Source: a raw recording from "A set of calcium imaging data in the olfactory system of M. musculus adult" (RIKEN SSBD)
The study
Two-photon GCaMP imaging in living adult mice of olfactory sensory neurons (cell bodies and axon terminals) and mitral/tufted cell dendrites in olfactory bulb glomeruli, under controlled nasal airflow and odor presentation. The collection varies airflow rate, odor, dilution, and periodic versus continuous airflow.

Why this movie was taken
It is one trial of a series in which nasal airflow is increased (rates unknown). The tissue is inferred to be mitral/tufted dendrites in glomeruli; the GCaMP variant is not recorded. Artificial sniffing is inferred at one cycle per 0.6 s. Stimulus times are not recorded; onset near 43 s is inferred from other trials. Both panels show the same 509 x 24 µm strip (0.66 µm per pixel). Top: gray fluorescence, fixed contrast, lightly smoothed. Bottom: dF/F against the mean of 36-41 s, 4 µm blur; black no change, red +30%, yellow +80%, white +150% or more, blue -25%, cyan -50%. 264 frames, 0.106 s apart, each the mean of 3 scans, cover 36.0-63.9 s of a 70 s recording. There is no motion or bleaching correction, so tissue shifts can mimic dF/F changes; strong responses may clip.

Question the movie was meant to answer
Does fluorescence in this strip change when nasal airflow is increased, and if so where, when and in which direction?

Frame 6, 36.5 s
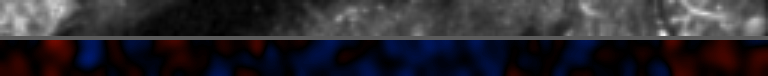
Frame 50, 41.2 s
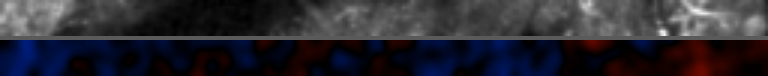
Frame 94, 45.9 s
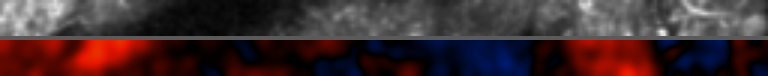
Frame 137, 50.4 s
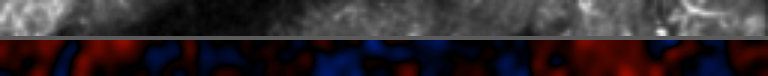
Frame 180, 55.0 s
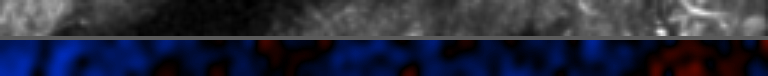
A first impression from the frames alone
Two separated dendritic territories are recruited near the inferred flow onset while their neighbours are not. Seen: from about 43.6 s the end neuropil and flank rise to about +60% and the bounded stretch, about 52 µm wide, to about +45%. The middle between them stays near or slightly below baseline, and the far-end dendrites make only one or two enlarged peaks. The bounded stretch has abrupt edges, and fine processes hold their places. Known from other work: many sensory neurons respond to air pressure as well as odor. Inference: the flow increase selects glomeruli rather than raising drive everywhere, and does so transiently. Stimulus times are not recorded, so the link to flow is unproven.

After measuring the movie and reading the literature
Extra airflow probably excites only some smell-map territories
In one recording from a mouse olfactory bulb, two separated stretches of tissue brightened strongly but briefly around the time nasal airflow was probably raised, while neighbouring stretches changed little, as published work on airflow-sensitive glomeruli would lead one to expect.

What is missing comes first: this is one trial without stimulus times, and no companion movie, constant-flow control or calcium-insensitive marker could be examined. The spatial pattern is seen; its cause is untested.

The strip crosses several patches of glomerular neuropil in a living mouse bulb. Before the event 23 of 26 bright bins follow the artificial sniff at one cycle per 0.6 s. At about 43.7 s two regions break from that steady state. The neuropil at the left end and its flank rise by 60-85%, and a 50-µm stretch about 340 µm away rises by just over 50%. They start within 0.1 s of each other, reach half by about 46 s and baseline by about 50-51 s. In all, 9 of 26 bins rise by more than 0.3. Six others, in and near the far end, rise by 0.06-0.12, and 11 stay within 0.05. So the first reader's observation is correct, but the contrast is graded.

It is not movement. The tissue shifted by about 0.2 µm in plane, which changes no region by as much as 1%, and fine texture is preserved. Nor can averaging three scans or cropping create a two-second local rise. The spread into the dark gap is a large percentage of almost no light, and the flank decays more slowly than the end, so there may be three units.

"Neighbours are not recruited" needs care. The far processes follow the sniff as strongly as the end does, at an earlier phase, and make two clearly enlarged peaks. Across bins, stronger followers did tend to rise more (Spearman 0.48), so I drop any claim that the two are unrelated.

The best explanation is that glomeruli differ in how strongly they respond to greater airflow, and that the response adapts. A trace odor carried by faster flow, or a spontaneous burst, is not excluded; a smaller rise at 42.5 s leaves the onset uncertain.

The field would not be surprised. The nearest paper opened states that raising nasal airflow increases amplitude in several glomeruli without altering phase, citing the likely source study; another cites airflow responses in about half of sensory glomeruli. The likely source, Iwata and colleagues 2017, could not be opened.

The small remainder is that all 9 strong responders, and none of the other 17 bins, end more than 10% below baseline. Drift of about 1 µm and a loss of texture match in the end make focus change a serious alternative. Repeated trials aligned to pressure, with motion correction, would decide.

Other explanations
(a) Contaminant odor or residue carried by the faster flow: about 15%. For: selective patches and a brief course are what an odor gives. Against: the record labels the series as airflow only. Not excluded.

(b) Spontaneous or state-dependent burst unrelated to flow: about 13%. For: single trial; a smaller precursor at 42.5 s; the file starts at 36 s, so earlier bursts would be missed. Against: nothing comparable in 36-42 s or after 50 s, and onset close to the time inferred from sampled trials of the series. Not excluded.

(c) Motion, focus or display artefact as the cause of the main rise: under 2%. Against: 0.2 µm measured in-plane shift, under 1% predicted change, texture kept, and sharp borders. Axial shift is not measured directly.

(d) Lateral inhibition of the middle: 8 of 26 bins go slightly negative and 4 fall below their own earlier range, by 0.05 at most. Possible, but too small to separate from drift.

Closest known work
Nearest opened: PMC12506969 (passages read). It states that a nasal airflow increase enhances amplitudes in several glomeruli without changing phase. Same: amplitude gain in some glomeruli. Differs: it reports this from other work; its own imaging is of inhibitory granule-layer cells. Left as new: only the details of this one trial (decay, later fall below baseline), neither established.

PMC13116878 (passages read): airflow-evoked responses in a fraction of glomeruli with glomerulus-specific size; basal activity falls after nostril plugging. Differs: slow basal ratio maps, no flow step.

PMC3027679 (passages read): rat simulated flow; deodorized air entrains some mitral/tufted cells, spontaneous activity of some cells changes with flow rate, slow LFP without odor does not. Differs: electrophysiology, no glomerular map.

PMC3398873 (passages read): tonic component of odor-evoked glomerular signals depends on flow rate, phasic on inspiration volume. Differs: odor present, dye imaging in rat.

PMC6597857 (passages read): 9.5% of superficial tufted and no mitral cells respond to clean-air inhalation at fixed flow.

PMC8007577 (passages read): background on respiration drive only.

PMC6596515, Wu et al. 2017 on airflow patterns: tried, not open.

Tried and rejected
Motion as the cause: registration plus simulated shifts and texture correlation. Rejected for the main rise, not for the late phase.

Motion as the source of the sniff rhythm: frame shift at 1.67 Hz is 0.01 px or less; rejected for end and far.

Uniform bleaching as the cause of the late fall: non-responding bins range from -0.06 to +0.11 while all 9 responders fall below -0.1; rejected. Bleaching specific to bright or active tissue, and focus drift, are not.

Projection, averaging or excerpting: the strip is a small crop of one plane, frames are means of 3 scans, lightly smoothed. None of these can create a rise lasting about 2 s in some places only; they could hide faster timing, and the 36-64 s excerpt could hide earlier bursts. The shared 36-41 s baseline does not matter, since 41-43.5 s gives the same contrast.

Phase change during the presumed stimulus: bounded -32 degrees and flank +24 against pre plus late, end +12, far +3, middle +28 (not significant). Not claimed: windows chosen after viewing, mixed signs, about 6 frames per cycle.

A common step at 57 s: the largest drop in end (-0.10) and bounded (-0.11), not in flank.

